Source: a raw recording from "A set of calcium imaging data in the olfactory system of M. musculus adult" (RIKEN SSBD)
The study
Two-photon GCaMP calcium imaging in living adult mice of olfactory sensory neurons and of mitral/tufted cell dendrites in the olfactory bulb, under controlled nasal airflow. The collection varies airflow rate, odor, dilution, and periodic versus continuous airflow; each movie is one trial.

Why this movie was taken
It is one trial of a concentration series with odor mixtures. A tracheotomized mouse gets artificial sniffing, one cycle per 0.6 s (inferred), and a mixture containing valeraldehyde at 1:300 (from the file label; proportions unknown). The indicator is GCaMP3, brighter when calcium rises, in mitral/tufted cells (dendrites in glomeruli, inferred). Both panels show the same 509 x 24 µm strip, 0.66 µm per pixel. Top: fluorescence, lightly smoothed. Bottom: dF/F against the mean of 48-53 s, blurred by 4 µm: black no change, red +30%, yellow +80%, white +150% or more (clipped), blue -25%, cyan -50%. The 207 frames are 0.106 s apart, each the mean of 3 scans, covering 48.0-69.8 s of a 73 s recording. Odor onset is not recorded; about 55 s is inferred from sampled trials of the series. Motion and bleaching are uncorrected.

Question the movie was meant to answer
Does fluorescence change around odor presentation, where along the strip, in which direction and with what time course, and does it follow the sniff cycle?

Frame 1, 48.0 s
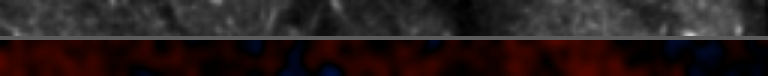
The mitral and tufted cells of the olfactory bulb are resting here, before the inferred odor onset, with modest calcium in their dendrites. Each cell sends its apical dendrite into one glomerulus, where it branches into a tuft and receives glutamate from axons of sensory neurons sharing one odorant receptor. Depolarization opens calcium channels in the tuft, and GCaMP3 brightens. Periglomerular and other local interneurons can inhibit the tufts, so an odor may raise calcium in some glomeruli and lower it in others.

The strip crosses mottled patches of GCaMP3-bearing neuropil, probably parts of several glomeruli, parted by dim gaps that probably hold vessels or unlabelled cells; a few thin bright processes look like dendrites. Much of the neuropil sits slightly above its own 48–53 s mean, while small areas sit slightly below it. This could be spontaneous or airflow-driven activity, since sensory neurons also respond to airflow, but bleaching, noise or tissue motion would look similar, and one frame cannot separate them.

With the tracheotomy, artificial sniffing sets when odor reaches the epithelium, roughly every 0.6 s. The trial tests which glomeruli the valeraldehyde-containing mixture excites or suppresses, and whether their calcium follows each sniff or blends into a sustained rise through GCaMP3's slow decay.

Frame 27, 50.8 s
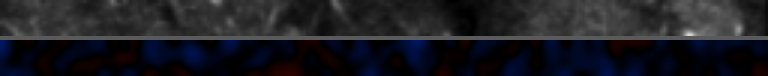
The mitral and tufted cells show no odor response yet, but their calcium already beats with a rhythm matching the artificial sniff. GCaMP3 rises and falls every 0.60 s across the neuropil, carrying the tufts a few percent above and below their mean in each cycle, while no glomerulus starts a lasting rise or fall. The beat differs between patches: it swings by about 13% in one, 7–10% in most others and only 5% in the bright end patch, and one broad patch peaks almost 0.1 s after the rest.

This rhythm needs no odor. In other mice, moving air alone locks sensory neurons and their target cells to the sniff, probably in part because sensory neurons feel the airflow (PMC7378796), and the matching period makes such airflow-driven input the likeliest cause here. Traces of odor in the air could add to it. Tissue movement is a weaker explanation, since the structures shift sideways by less than 0.1 µm with the beat, although small movement through the focal plane is not excluded. The recovery in every cycle also rules out bleaching as the source of the slight excess in the first frame. An odor response would have to exceed or reshape this resting beat.

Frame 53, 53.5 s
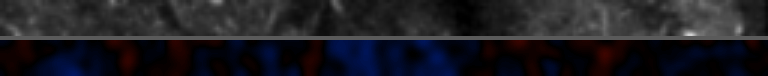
The mitral and tufted cells keep their resting beat, and no glomerulus enters a lasting calcium rise or fall before the inferred odor onset. The neuropil still brightens and dims once every 0.6 s, with the same swing and the same differences between patches as before, so the drive reaching the tufts with each sniff is steady. Such regularity fits airflow-driven sensory input repeated by the artificial sniff. GCaMP3 can follow it: transients in beating heart cells decay in about 0.2 s with this indicator (PMC4630588), so the quick falls do not by themselves require tissue movement.

One thin process within a neuropil patch, probably a dendrite, behaves differently. Its calcium stays about 5–9% above baseline from 52.3 to 53.5 s, through two sniffs, while the neuropil on either side only cycles. A brief spontaneous depolarization or burst in a single cell would produce such a local event, whereas a focus shift should also have changed its neighbours; the signal is small, so this remains a guess.

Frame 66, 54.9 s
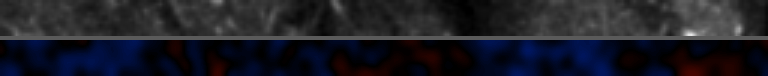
The mitral and tufted cells are still in their resting beat up to 54.9 s, and no glomerulus starts a lasting calcium change as the inferred odor onset approaches. Broad peaks at 53.9 and 54.5 s and troughs at 53.6, 54.2 and 54.8 s continue the 0.6 s rhythm at its earlier size, so sniff-by-sniff input is neither growing nor fading.

At 54.9 s the tufts are leaving a trough, and not all together. The end patch and one middle patch are already back at or just above baseline, while the neuropil beyond them is still about 4% below. Small differences in when airflow-driven input reaches each glomerulus would explain this staggered climb better than the whole tissue moving at once, and none of it exceeds the resting beat.

The calcium in the thin process returned to baseline by 53.6 s, so its rise was a brief event of little more than a second.

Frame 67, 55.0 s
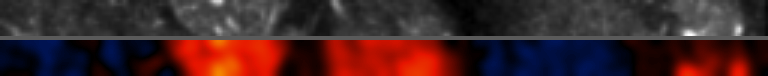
The mitral and tufted cells of at least two probable glomeruli have just been strongly excited, very likely by the first odor-laden sniff reaching the epithelium near the inferred onset. Within one 0.1 s step their GCaMP3 signal jumps from around baseline to about +30% in one and +25% in the other, several times the resting sniff pulse. The jump starts just after a resting trough, where each sniff's pulse normally begins to climb. It fills two neighbouring neuropil patches almost edge to edge, while the dim gap between them barely changes. Such a synchronous rise across whole tufts fits a volley of glutamate from sensory axons whose receptors bind the mixture, opening calcium channels throughout each tuft.

The bright end patch also rises, to about +10% on average and +25% in two bright spots. The neuropil on either side of the responding pair stays slightly below baseline, as it was at 54.9 s, so this is no evidence yet of inhibition. That selectivity, with structures holding their places, argues against tissue movement. Whether the calcium persists or follows each sniff remains open.

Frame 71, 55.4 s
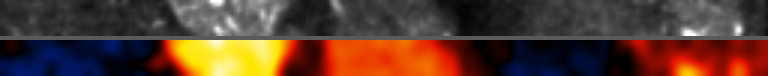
The mitral and tufted cells of the two responding glomeruli hold their calcium high after the first volley instead of letting it fall. The stronger one climbs from about +30% to +75% by 55.2 s and is still rising, near +90%, at 55.4 s. The weaker one reaches about +40% at 55.1 s and stays there, with a small dip at 55.3 s no larger than the resting beat. Different levels suggest different drive from the two receptor types, though resting brightness also scales dF/F. Less than one sniff has passed, so slow indicator decay could help hold the signal.

The end patch recruits more gradually: two bright spots, perhaps tufted cell bodies or thick dendrites, reach about +60% and +40%, while the neuropil around them only reaches +20%. This could be weaker or later input, or out-of-focus light.

The neuropil between and beyond these patches skips a beat. It should have pulsed to a few percent above baseline near 55.1–55.2 s, as in every earlier cycle, but stays 2–5% below. Fast inhibition recruited by the first volley could cancel the pulse, as could odor suppressing those sensory neurons or a brief change in airflow when the odor is switched on; the movie cannot tell these apart.

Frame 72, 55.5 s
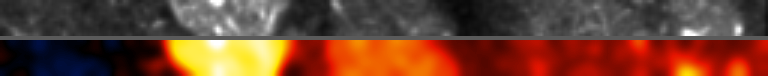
The mitral and tufted cells in the neuropil between the second responding glomerulus and the end patch now join the response. Their GCaMP3 goes from just below baseline at 55.4 s to about +20% within one 0.1 s step, across the whole territory and weakly into the neighbouring dim gap. This is four times the largest resting pulse seen there, so tissue movement of the resting kind cannot account for it.

The rise comes 0.5 s after the first volley, at the start of the next sniff. The two early responders step up with it, the stronger from about +90 to just over +100% and the weaker to about +45%, so a second odor-laden sniff probably reaches all three. Sensory axons that are only weakly activated by one sniff could need this second dose to drive their tufts.

The neuropil beyond the strongest glomerulus is still just below baseline, so the input is not strip-wide. Sustained inhibition in the newly raised region now looks unlikely. The end patch's neuropil also lifts slightly around its bright spots.

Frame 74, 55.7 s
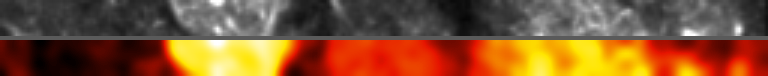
A third probable glomerulus is now clearly excited. Between the second responder and the end patch, GCaMP3 in mitral and tufted tufts climbs from about +20% to +50% at 55.6 s and +70% at 55.7 s, while fine branching dendrites brighten. The rise fills a bounded territory and hardly touches the end patch's neuropil.

This glomerulus responds on the second sniff, about 0.5 s after the first pair. Its sensory neurons may respond more slowly or need a second odor-laden sniff, or early local inhibition may have delayed its tufts. The second sniff also shows in the early responders: the strongest reaches its highest calcium, about +105% at 55.6 s, up from +80% at 55.3 s, and the second peaks near +46% at 55.5 s.

The second then slips to about +35%, a fall no larger than its usual decline between sniffs, so lasting adaptation or inhibition is not shown. The neuropil beyond the strongest rises to about +6%, so its ordinary sniff pulse has returned after the missed beat and sustained inhibition there is unlikely.

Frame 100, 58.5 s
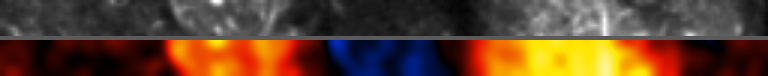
The mitral and tufted cells now split into three response types, probably while the odor is still on, and the two excited glomeruli beat with every sniff. The third builds to peaks of about +110% near 57.5 s and falls by about 25 points between sniffs. The first adapts, its peaks sinking from about +90% at 56.2 s to +50% at 58.6 s. The third peaks roughly 0.1 s after the first in each cycle, so their axons or circuits deliver the same sniff at different times.

In the second responder excitation collapses: GCaMP3 falls from about +35% at 55.7 s through baseline by 56.9 s and sits 5–12% below it in the last second, and its sniff pulse shrinks to less than half its resting size. Periglomerular or short-axon cells could inhibit it, perhaps driven by neighbouring glomeruli. Odor-suppressed sensory input is at least as good a candidate: in other mice, lowered mitral and tufted calcium nearly always comes with lowered glutamate (PMC8059884).

A dendrite within the third glomerulus reaches about +140%, and the end patch's bright spots fade almost to baseline. Opposite changes filling separate glomeruli cannot come from focus drift.

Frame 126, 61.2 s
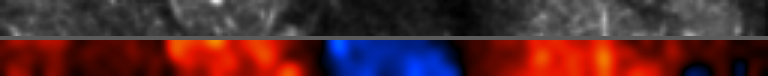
The third glomerulus abruptly loses its drive. Its mitral and tufted tufts pulse with each sniff until 60.6 s, with peaks that adapt slowly from about +100 to +85%. The next pulse then fails, and GCaMP3 drops from about +65% at 60.7 s to +30% at 61.2 s with no further beat. A missing pulse after some ten odor-driven ones fits the odor ending near 60.7 s, almost 6 s after the first response, though offset is not recorded and a sudden inhibition would look similar.

The first responder keeps beating at the sniff rhythm, swinging between about +20–30% and +45–50%, so its input has not stopped. Lingering odor, slow receptor deactivation or airflow-driven input could maintain it. The end patch lifts briefly to about +15% near 61.0 s, just as the third fails.

The second responder sinks further, from about 7% to 17% below baseline, and is still at its lowest as the third collapses. Inhibition driven only by that neighbour, with rapid recovery, therefore looks less likely; slower inhibition, inhibition from other glomeruli or reduced tonic sensory input remain possible.

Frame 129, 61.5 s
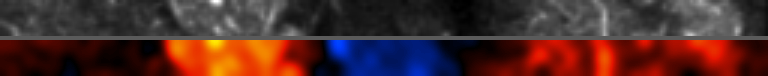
The mitral and tufted cells of the first responding glomerulus receive their next sniff's volley. Their calcium bottoms at about +20% at 61.3 s and climbs to nearly +50% by 61.5 s, the same rise as one sniff earlier, so this is one beat of a continuing rhythm and not a new burst. Sensory input from lingering odor or airflow could drive it.

The third glomerulus misses this sniff as well: its neuropil slides from about +30 to +20% without a pulse, while its thick dendrite stays near +40%. Its input has probably stopped, or inhibition holds it down.

The main change is in the end patch. Its neuropil brightens from about +5 to +25%, ahead of the two bright spots that led the first response, so a different set of dendrites is probably being excited now. This could be an off-response, late input or release from inhibition. The third glomerulus, lying between, shows no such lift, so shared tissue movement is an unlikely cause.

The second responder stays suppressed, slightly less deeply, about 12% below baseline.

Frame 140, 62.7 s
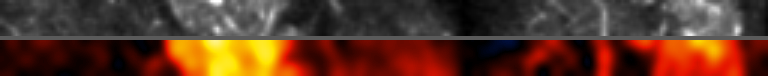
The first responder's mitral and tufted cells keep pulsing at the sniff rhythm, and more strongly. GCaMP3 peaks near +55% at 61.7 s, sinks to +40% at 61.9 s, reaches about +70% at 62.2 s, drops to +45% at 62.5 s and is back near +70% at 62.7 s. Each 0.6 s sniff evidently still brings a sensory volley, and the drive or the excitability behind it is growing.

The second responder starts escaping suppression on the same beats: from about 16% below baseline it lifts to baseline at 62.2 s, sinks back to −9% at 62.5 s, then reaches about +15% at 62.7 s. Inhibition is probably waning or tonic input returning, letting sniff-driven input through, but one moment above baseline is not yet recovery.

The third keeps fading, from about +20 to +10%, with no pulse at all while its neighbours on both sides beat. Even its resting sniff pulse is gone, so its input or responsiveness is cut; and tissue movement cannot be the main cause of pulses that skip it. The end patch instead builds across its whole neuropil to about +40–45%, also in sniff-timed steps, as late excitation or release from inhibition would produce.

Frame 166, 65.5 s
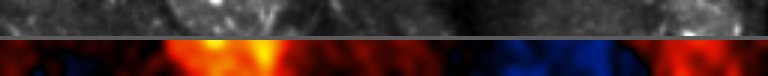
The second and third glomeruli have exchanged states. The third glomerulus's mitral and tufted cells lose their last excess calcium by about 63.8 s, when the dendrites that stood out during excitation fade back into the neuropil. The whole territory then sinks to about 7% below baseline by 64.3 s, a little deeper in its core, and is still there at 65.5 s with no sniff pulse. Delayed inhibition, after-hyperpolarization or lost sensory input after strong activation could all lower calcium and silence the resting beat together.

The second glomerulus is no longer suppressed. It pulses with every sniff, from troughs of about +3 to +9% to peaks that grow from +16 to nearly +30%, so its low moments are sniff troughs and not renewed inhibition. Release from inhibition with continuing sensory drive would fit; reciprocal inhibition between these neighbours is possible but unproven.

The first responder beats between about +50 and +75%, and the end patch between about +25 and +40%, peaking about 0.1 s before the first. Both thus remain excited well beyond the third's decline. The third's silence beside three beating territories again argues against movement as their common cause.

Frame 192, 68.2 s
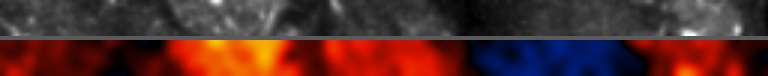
The mitral and tufted cells of the second glomerulus stay released from suppression and pulse once per sniff with those of the first. GCaMP3 in the second reaches +26 to +29% at 65.8, 66.4, 66.9, 67.6 and 68.2 s and falls to about +7 to +10% between, so each 0.6 s sniff still brings a sensory volley of constant size. The low value at 65.5 s was one of these troughs.

The first responder keeps the same beat while running down: its peaks fall from about +68 to +47% and its troughs from +49 to +31%. The end patch weakens in parallel. Odor clearing from the epithelium, sensory adaptation or waning disinhibition could cause this, but the second glomerulus does not share the decline, so the airflow itself is probably unchanged. A small spot at the first's edge, perhaps a cell body or thick dendrite, brightens instead, from about +25 to +40%, and so belongs to a differently driven cell.

The third glomerulus stays about 7% below baseline with no pulse. Sustained inhibition, after-hyperpolarization or lost sensory input remain possible; uniform bleaching is unlikely, because the neuropil flanks still pulse at or above baseline.

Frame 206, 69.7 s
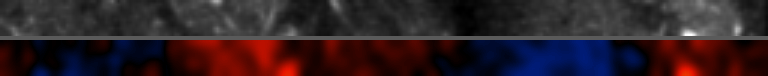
The mitral and tufted cells of the first two glomeruli still pulse together, once per artificial sniff, while the first winds down. The second peaks near +27% at 68.2, 68.9 and 69.4 s and falls to about +8% at 68.5 and 69.2 s, so its sniff-driven input holds steady. The first's peaks drop from about +47 to +40 and +33%, and its troughs from +24 to +14%, suggesting waning drive as odor clears or axons adapt.

The small spot at the first's edge stays at +40–50% until 69.4 s, with little sniff rhythm, and only then weakens to about +30%. The end patch's neuropil also weakens, to about +10%, while one of its bright spots stays higher.

The third glomerulus remains about 8% below baseline without pulses, whereas the flanking neuropil beats as it did at rest. Its undershoot therefore persists, and its cells still lack even the airflow-driven input or excitability they had before the odor.

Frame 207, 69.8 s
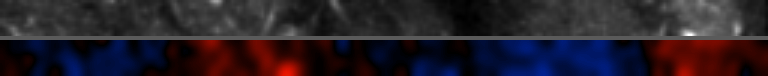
The mitral and tufted cells of the first two glomeruli drop into a trough as the record ends, for the first the deepest since odor onset. Within 0.1 s GCaMP3 in the first falls from about +14% to +8%, with parts of its tuft almost at baseline, while the second returns to baseline. The spot at the first's edge stays raised, near +30%. This trough comes about 0.6 s after the one at 69.2 s, as expected if sensory drive lapses between artificial sniffs.

It is some 10 points lower than the previous trough in both, so the residual drive is probably running out, but it cannot be read as recovery because another sniff might lift both again. The third glomerulus, still about 8% below baseline, and the end patch, still about +10%, hardly change in this last step. Their steadiness argues against a shared tissue movement and shows that the opposite after-effects of the odor outlast the record.

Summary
Mitral and tufted cells receive glutamate from odor-specific sensory axons in glomeruli, where local interneurons can inhibit them; GCaMP3 reports the resulting calcium in their tufts. Before odor the tufts already beat by 5–13% every 0.6 s. At 55.0 s the first two probable glomeruli were excited within 0.1 s, and the end patch more weakly, while neighbouring neuropil missed one beat. The third followed on the second sniff, at 55.5 s, and pulsed up to about +110% by 57.5 s. The second fell below baseline from 56.9 s, to −17% by 61.2 s, and recovered at 62.2–62.7 s. The third's pulses stopped after 60.6 s; it passed baseline at 63.8 s and stayed 7–8% below, without its resting beat. The first never lost its excitation: it pulsed throughout, adapting to about +20–50%, growing again to +50–75% at 62–65 s, then running down. The end patch brightened late. By 69.8 s the first was near +8% and the second at baseline in a sniff trough, the third was still low and the end patch about +10%.

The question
The movie answers most of it. Fluorescence changes near the inferred onset, in bounded territories and in both directions: excitation of the first pair (55.0 s), excitation of the first and third with suppression of the second (58.5 s), late excitation of the first and end patch (62.7 s), and an undershoot in the third (64.3–69.8 s). It follows the sniff cycle: a 0.60 s rhythm is present at rest, during odor in the first and third (the third about 0.1 s later), and afterwards in the first, second and end patch. The third's silence after its response, beside beating neighbours, and sideways shifts below 0.1 µm make movement a minor contributor at most. In two benzaldehyde-mixture trials of the same strip the resting beat, the early pair, the delayed third and the missed beat recur. Without a sniff trace, odor timing or a blank trial, true latency, offset and attribution to the odor remain uncertain.

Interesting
1. The second glomerulus switches from excitation to suppression as the third builds, loses most of its sniff pulse, and is released after the third fails. Lateral inhibition is possible. However, in a benzaldehyde trial (1:900) where the third responds as strongly, the second's average stays near baseline during the odor, and elsewhere suppressed mitral/tufted calcium usually accompanies reduced glutamate (PMC8059884). The sequence is certain, the cause is not. Imaging sensory terminals or glutamate, and silencing short-axon cells, would test it.

2. The third glomerulus starts about 0.5 s late, stops within one sniff, and then lacks even its resting beat for at least 5 s. Slow receptor activation or a need for a second sniff could delay it; lost sensory input, inhibition or after-hyperpolarization could silence it. I am confident of the delay and the lost beat, and moderately of the undershoot, since bleaching is uncorrected. Shifting onset against sniff phase, terminal imaging and longer recordings would help.

3. The first glomerulus grows again and the end patch brightens as the third fails. In the two benzaldehyde trials the first instead falls after the odor, so its late growth is not a general consequence of odor offset. Lingering odor, an off-response or disinhibition are possible; confidence in the cause is low. A photoionization detector, varied odor durations, single-component trials and an airflow-only control would separate them.

